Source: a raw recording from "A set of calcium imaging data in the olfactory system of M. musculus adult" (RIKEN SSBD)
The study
In vivo two-photon GCaMP imaging of the adult mouse olfactory system (sensory neurons, their axon terminals in glomeruli, and mitral/tufted cells), comparing activity during nasal airflow and during odors at several dilutions.

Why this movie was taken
It is one of many odor trials, not chosen for what it shows. A tracheotomized living mouse with GCaMP3 (brighter when calcium rises) in mitral/tufted cells, probably dendrites in glomeruli, receives 'Hex' (hexanoic acid or hexanal) at 1:100 for 12 s, with artificial sniffing, one cycle per 0.6 s (inferred). Odor onset is not recorded; about 55 s is an estimate from signal timing in sampled trials of this series, putting the end near 67 s. Both panels show the same 223 x 24 µm strip, 0.66 µm per pixel. Top: fluorescence in gray. Bottom: dF/F against the 48-53 s mean, blurred by 4 µm: black no change, red to yellow to white increases, blue to cyan decreases. Frames are 0.092 s apart, each a mean of 3 scans, covering 48.0-75.8 s of 81 s. No motion or bleaching correction; detector offset not subtracted.

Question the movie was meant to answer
Does fluorescence in this strip change around the odor exposure or with the sniff cycle, and if so where and when?

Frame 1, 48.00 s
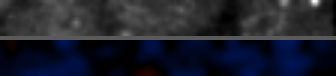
Mitral and tufted cells are the olfactory bulb's output neurons. Each typically sends one apical dendrite into a single glomerulus, where it branches into a tuft and receives glutamate from the axons of sensory neurons that share one odorant receptor. Periglomerular and short-axon cells shape that input, partly through inhibition. Calcium enters the tufts during synaptic drive and spiking, so GCaMP3 reports activity, smoothed by the indicator's own kinetics. Because the animal breathes through a tracheal tube, the artificial sniff alone sets nasal airflow. In other work, airflow itself can drive sensory neurons mechanically, so the cells may already carry a sniff rhythm onto which the six-carbon odorant will add excitation or inhibition.

Here the labelled neuropil forms broad, finely mottled patches separated by darker gaps, probably dendritic tufts of neighbouring glomeruli with unlabelled cells or vessels between them. The few compact bright spots could be thick dendrites cut in cross-section or small somata; this strip cannot decide.

About 7 s before the estimated odor onset, the cells are near rest. Calcium signal sits slightly below the baseline mean over much of the strip, with two small, weak rises. That could be a low point of the sniff cycle, spontaneous fluctuation or noise, which one frame cannot separate.

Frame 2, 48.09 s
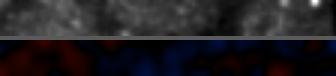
The mitral and tufted cells are still near rest, and no odor response is visible. The leftmost patch of neuropil, possibly one glomerulus's tufts, moved from mostly just below its baseline mean to slightly above it across about 60 µm, while the middle patch stayed at or below baseline. A rise shared across one patch is what a sniff-driven volley from its sensory axons would produce, since tufts in a glomerulus share input. However, the change is small and spans one 0.09 s step, so noise or slight tissue movement could also explain it. A sniff-locked signal should return about every 0.6 s, or six to seven frames.

The weak rise near the lower edge of the middle patch in the previous frame has already become a weak decrease. GCaMP3 usually takes several hundred milliseconds to decay, so that rise was probably noise or movement rather than a calcium transient. The scattered weak rises in the right-hand patch deserve the same caution.

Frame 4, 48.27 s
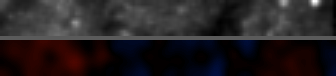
The left patch's tufts probably received a brief shared excitation before any odor. Their calcium signal has now stayed above baseline for three successive frames, strongest around 48.18 s and partly lower by 48.27 s. That persistence weakens my earlier suggestion of single-frame noise, and a fast rise followed by a slower fall is what GCaMP3 would show after a short volley. The compact spot in this patch kept its place, which argues against a large sideways shift, although a small focus change could still brighten one region.

The middle patch remained at or slightly below baseline, while the right patch rose only faintly. If these are separate glomeruli, such a difference could arise because their sensory axons carry different receptors and so differ in airflow sensitivity. The strongest spots within the left patch moved from frame to frame, so they are probably noise, not individual dendrites firing. If the sniff drives this rise, it should peak again near 48.8 s.

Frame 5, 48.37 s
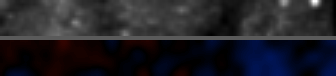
The left patch's tufts are probably returning toward rest after their brief excitation, as calcium is cleared and GCaMP3 releases it. Their signal peaked near 48.18 s and is now only faintly above the baseline mean, with small areas already below it. This slower fall still fits a short sniff-driven volley, but a single weak rise and fall cannot establish a rhythm.

The right patch changed differently: across roughly 35 µm, its signal went from slightly above baseline to about 5% below it within one 0.09 s step. A drop shared by so much neuropil is too large to be pixel noise. These tufts may be falling into a trough between volleys, helped perhaps by inhibition from periglomerular cells. The two compact bright spots kept their places, so the tissue did not slide sideways, and the middle patch shows only small, mixed changes, so a focus shift would have to spare it. One step cannot settle whether this is neural, and its earlier rise was too faint to count as a separate event.

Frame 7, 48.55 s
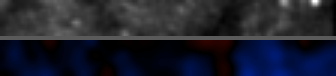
The left patch's tufts have returned to rest, and their calcium signal now sits slightly below the baseline mean, as it did at 48.00 s. A rise to about 48.18 s and a fall to the starting level within 0.55 s would fit one 0.6 s sniff cycle. Because the baseline averages many cycles, the quiet phase of a rhythm should read as a small decrease. The next test is a new rise in this patch by about 48.8 s.

The right patch's signal fell further, to about 11% below baseline at 48.46 s across most of its width, and has only begun to recover. Its swing is deeper than the left patch's, which would fit stronger airflow drive followed by a quiet phase between volleys; inhibition from periglomerular cells could deepen it. A focus shift remains possible, since the compact spots holding their places excludes only a large sideways shift, but the middle patch stays near baseline. The brief rise in the dim gap beside it is probably noise, where little fluorescence exaggerates dF/F.

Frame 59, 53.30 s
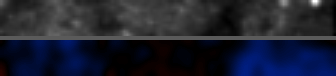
The mitral and tufted tufts keep a shared pre-odor rhythm that is now well established. Since 48.55 s the right patch has peaked eight times, from 48.73 to 52.94 s, at about the 0.6 s artificial sniff interval, swinging from roughly 10% below baseline to 4-9% above it. The left patch repeats the same cycle at a little over half that size. Airflow through the nose is probably making sensory axons release glutamate onto these tufts even without added odorant, and the two patches' different swings could reflect receptors of different airflow sensitivity. The middle patch carries only a trace of the rhythm.

In the latest cycle the right patch peaked near 52.94 s and the left near 53.03 s, but in several earlier cycles both peaked in the same frame, so any lag is shorter than one 0.09 s step. The compact spots do not shift in time with the sniffs and the gaps between patches barely change, which makes movement a poor explanation. The rapid fall after each peak suggests that calcium and GCaMP3 recover quickly enough in these tufts to follow single sniffs. No sustained change is visible that would suggest odor has arrived.

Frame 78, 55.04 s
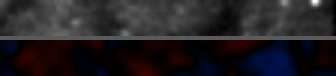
The mitral and tufted tufts are still following the pre-odor rhythm. Calcium signal was low in the right and left patches at 54.49 s. The right patch rose first, peaking near 54.77 s; the left patch was strongest about one frame later, and the middle patch rose very weakly and last, near 54.95 s. The right and left peaks continue the unbroken 0.6 s series, as expected if each airflow pulse makes sensory axons release glutamate onto these tufts.

The left patch tends to follow the right, by roughly 40-50 ms on average over the cycles so far. Different receptor input or local inhibition could cause such a lag, and one rigid focus shift, which should affect all patches together, is a poorer explanation. The right patch also recovers sooner: by 55.04 s it is already slightly below baseline while the left has not yet dipped.

No odor response is visible, but odor may have only just started.

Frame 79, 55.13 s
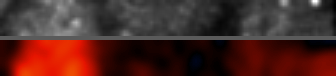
The left patch's tufts have abruptly entered strong, shared excitation, the first event clearly larger than the sniff rhythm and probably the start of the odor response. Within one 0.09 s step, their GCaMP3 signal went from 2% to about 31% above baseline, several times any earlier sniff peak, across about 50 µm and ending near the edges of the patch. Such a synchronous, bounded rise supports these tufts belonging to one glomerulus, whose sensory axons share a receptor sensitive to the odorant and release glutamate together.

The timing suits the first sniff that carries odorant: about 0.64 s after the previous upstroke the next one is due, and the right patch also starts upward in this same step. The right patch's gain, from 3% below to 10% above baseline, is only slightly larger than its usual first step of a sniff, and the middle stays near baseline, so neither shows a clear odor response yet. Size, not phase, therefore sets the left patch apart. The compact spots hold their places and the dim gaps change little, arguing against sideways movement or stray light. Because 55 s was estimated from signal timing, it cannot independently confirm odor arrival.

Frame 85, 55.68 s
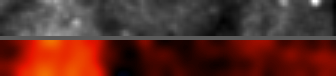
Both the left and the right patch's tufts have answered the first odor-laden sniff, the left about twice as strongly. Left-patch calcium signal climbed to about 62% above baseline at 55.41 s and dropped to 37% by 55.68 s. The right patch reached 28% at the same time, about three times its largest pre-odor sniff peak, and fell only to 12%, where earlier troughs lay below baseline. That is a clear odor response within the same sniff, so the right glomerulus is recruited without an extra cycle of delay. Its smaller size could come from a less sensitive receptor, fewer odorant-activated axons or stronger local inhibition.

In both patches a volley of glutamate from odor-activated sensory axons, followed by calcium clearance and GCaMP3 decay, explains the rise and fall. The fall is incomplete before the next sniff is due, so its signal should start from a raised level.

The middle patch shows no comparable transient, only a faint lift of about 5%, which argues against a field-wide focus shift. Its receptor so far gains little from this odorant.

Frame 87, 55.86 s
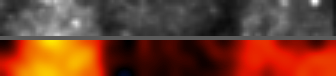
A second odor-laden sniff has probably reached the sensory axons, and both left and right tufts are responding again. Left-patch calcium signal rose from 55.77 s, about 0.6 s after its first odor-linked rise. It started from the unrecovered remainder of 37% but reached only about 60%, roughly the first peak again; just the brightest parts of the patch went slightly higher. The second volley therefore added less than the first, as would happen if the sensory axons release less glutamate, inhibition has begun to oppose them, or calcium and GCaMP3 approach their working limit.

The right patch climbed in the same 0.09 s step as the left and, at about 29%, slightly exceeds its first odor peak. Tissue around its compact bright spots rises less, possibly because high resting fluorescence shrinks dF/F.

The compact spot within the left patch also brightened in place, so it probably belongs to a responding cell. The middle patch remains only about 5% above baseline, showing that strong recruitment is still glomerulus-selective.

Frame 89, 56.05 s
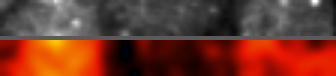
The left and right tufts are probably between odor-laden sniffs: the second volley has passed its peak, and calcium is being cleared faster than it enters. The left patch's GCaMP3 signal was highest near 55.86 s and has fallen from about 60% to 47%, staying far above baseline. The right patch still rose to 33% at 55.96 s and is back to 28% by 56.05 s. Its later turn could mean slower or longer-lasting sensory drive, but a one-frame difference is close to the sampling limit.

Both patches therefore carry a large remainder into the next sniff, expected to lift the left patch from about 56.4 s. That decline is too short to reveal receptor adaptation or inhibition.

The middle patch's tufts still show no sniff-paced transient, only a faint, even lift of about 6%. This may be weak drive, or light from out-of-focus responding tissue. A weak rise near its right-hand edge is no more than noise at this size.

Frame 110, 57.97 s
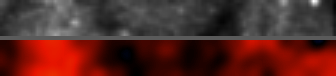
The left and right tufts respond to every odor-laden sniff, but the left glomerulus is already giving way while the right holds steady. Left-patch peaks went from about 60% at 55.86 and 56.50 s to 51% and 49% at 57.14 and 57.69 s, and the troughs between them sank from 29% to 24%. Right-patch peaks stayed at 33-35% with troughs at 11-14%. Successive volleys therefore do not keep summing, and in the left patch either the sensory drive weakens or local inhibition grows. Adaptation of the sensory neurons themselves is a good candidate, since in mice habituated by a prolonged odor, glomeruli still responded to direct stimulation of the sensory axons [PMC4585128].

In the last three cycles both patches peaked in the same frame, so their small pre-odor stagger is no longer resolvable under strong odor drive.

By 57.97 s both had dropped steeply, the left from 49% to 25% in under 0.3 s. The same steep fall follows every sniff and the tissue does not shift in time with it, so it is probably true calcium recovery. The middle patch stays about 5% above baseline, steady since the first odor sniff and without sniff-paced peaks.

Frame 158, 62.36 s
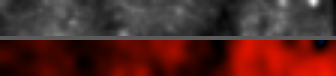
The left and right tufts have diverged during the odor: the left patch's response has shrunk to a weak sniff rhythm, while the right patch stays strongly driven. Left-patch peaks declined sniff by sniff from about 42% at 58.33 s to 16% at 61.90 s, and its trough reached baseline by 62.27 s, so it no longer carries a raised remainder. Right-patch peaks stayed near 30% throughout, with troughs about 10% above baseline, and it is rising again by 62.36 s.

The right patch's continuing response argues against odor having ended or airflow having failed; receptor adaptation, reduced transmitter release from sensory axons or local inhibition could each weaken the left glomerulus selectively.

The middle tufts have begun a slow recruitment. Their signal left its steady 5% near 60.5 s and is now about 12% above baseline, even when the other patches are at their trough. The compact structure at the patch's edge rose from about 60 s to roughly 24% near 61.7 s before easing. The tissue slid sideways by about 1 µm during these seconds, which can alter dF/F around small bright structures but hardly lifts a whole patch.

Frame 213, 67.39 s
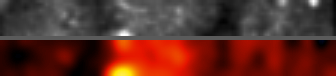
The middle patch's tufts have become the most strongly excited in the strip, while the left and right tufts are back to mostly sniff-paced activity. The middle glomerulus is recruited slowly, in an uneven ramp: about 12% above baseline near 62.4 s, bumps to 25-37% between 64 and 66 s, then a steady climb from 21% at 66.84 s to 35% now, even at 67.02 s when the left and right tufts dip toward baseline. Such weakly sniff-locked excitation could reflect slow odorant build-up, prolonged dendritic depolarization or release from lateral inhibition. Slowly facilitating glutamate input to mitral and tufted dendrites has been seen in mouse glomeruli, with hexanoic acid as one example [PMC8059884].

A compact structure at this patch's edge is now very bright in both panels throughout the cycle, probably a strongly active soma or thick dendrite. The tissue lies about 1 µm from its starting place, which could change this spot but not cause a growing, patch-wide rise.

The right tufts still peak near 67.20-67.30 s, but their peaks have slipped from about 30% to 20% and their troughs to 4%, suggesting adaptation, inhibition or fading odor. The ramp began well before the estimated 67 s offset, so it is not purely an off response, although the latest climb falls close to that time.

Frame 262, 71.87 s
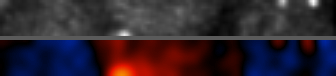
The middle patch's tufts have passed through the largest late event in the strip and are now winding down. Their calcium signal surged from about 35% at 67.39 s to 58% by 67.84 s and a peak near 70% at 68.39 s, with the compact edge structure reaching 118%, then fell over seconds to 15% now. A surge this close to the estimated end of odor suggests an off component: tufts released from inhibition, or input freed from suppression as the odorant thins, added to the slow ramp. GCaMP3 decay alone should not last seconds, so lingering odorant or sustained depolarization probably prolongs the return; prolonged glutamate input that declines slowly after odor is known in other glomeruli [PMC8059884].

The right tufts outlasted the estimated offset: they kept peaking at 18-24% with raised troughs until about 69.7 s, and only then dropped to peaks near 2% and troughs around 10% below baseline by 71.78 s. That delay fits odorant still leaving the nose. The left tufts had lost nearly all their sniff rhythm by 68 s and now fluctuate weakly, mostly below baseline.

The undershoot could reflect post-odor inhibition, reduced transmitter release, bleaching or drift. The right patch's compact spots cannot decide, because their slight rise on one side matches a sideways displacement of about 1 µm.

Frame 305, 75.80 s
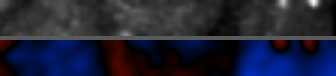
The middle patch's tufts have finished their late odor response, while the left and right tufts rest lower than before odor. Middle-patch calcium signal has settled within about 1-2% of baseline, and the compact structure at its edge has dimmed greatly, now 5-12% above. The recovery came while the tissue still lay about 1 µm from its starting place, which favors slow, reversible activity over lasting drift, probably as residual odorant cleared or prolonged depolarization ended. The weak raised band along that edge and in the dim gap could be the displacement itself.

The right tufts have kept following the sniffs from a lowered level: from 72 to 75 s they swung at 0.6 s intervals between about 10% below baseline and baseline, somewhat smaller than before odor, and only the last cycle is weak. Artificial airflow therefore continued, and these sensory axons still drive their tufts. The left tufts fluctuate less regularly, between about 2% and 13% below baseline.

The lowered floor could reflect lingering inhibition or adapted sensory axons. Bleaching or drift could also produce it, since the dark gap has dimmed a little too and the raised rims of the compact spots come from their displacement, so they cannot exclude uniform bleaching.

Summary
Sensory axons sharing one odorant receptor drive mitral and tufted dendrites in each glomerulus, and GCaMP3 reports the resulting calcium. The strip probably crosses three glomeruli. Before odor, left and right tufts followed every 0.6 s artificial sniff, the right with larger swings and about 45 ms earlier. At 55.13 s the left tufts jumped across the whole patch, and both left (62%) and right (28%) peaked with that first odor sniff at 55.41 s. The left response then shrank sniff by sniff, to 16% peaks by 61.90 s and almost none after 68 s, while the right held near 30% until about 63.7 s, declined gradually, and ended only near 70 s. The middle tufts stayed about 5% above baseline at first, ramped unevenly from about 60.5 s, surged after 67.4 s to 70% at 68.39 s, and recovered over about 6 s. By 75.80 s the middle was near baseline, and left and right lay about 8% below it, the right still mostly following sniffs.

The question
Yes. Fluorescence changes around the estimated odor period, differently by region: left and right within the first odor sniff at 55.13-55.41 s, middle seconds later with its peak at 68.39 s. It also changes with the sniff cycle: left and right oscillate at 0.60 s before, during and (more clearly in the right) after odor, while the middle does so only weakly. The modulation is confined to the patches and the tissue does not shift in step with it, so sideways movement does not explain it; focus changes are unlikely but were not measured. Three repeat trials of this field show the same sequence: left and right onset between 54.95 and 55.32 s, left fading, and a middle surge about 12 s after onset. All use the same odor and dilution, so odor specificity is untested without a blank, and true latency is unknown because onset was estimated from signals. A slow sideways drift of about 1 µm from 57 to 62 s limits readings near small bright spots and of the final few-percent undershoot.

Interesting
1. The middle glomerulus ramps slowly, then surges. In all four trials the surge is steepest 12.0-12.5 s after the response begins, which is when a 12 s odor would end. A slow facilitating input, as seen for glutamate with hexanoic acid [PMC8059884], could explain the ramp; the surge suggests release from inhibition or from suppressed input at offset. I am confident of the timing, not the cause. Vary odor duration: an off response should move with the offset. Image axon terminals alongside and block GABA receptors locally.

2. The left response fades within seconds while the right persists, in repeats too, so adaptation or inhibition is glomerulus-specific. I am confident of the divergence. Compare terminal calcium and glutamate release; fading already present there would point to receptor adaptation, which has been favored after prolonged odor [PMC4585128], or to presynaptic inhibition.

3. The right-before-left lag of about 45 ms nearly disappears in the first 3 s of odor (about 10 ms) and returns to 50 ms or more as the left response wanes; the three repeats agree. Strong odor drive may make the left tufts fire earlier in the sniff. I am moderately confident, since the lag is shorter than a frame and changing waveform could shift it. Record the sniff signal and scan faster, across several dilutions.

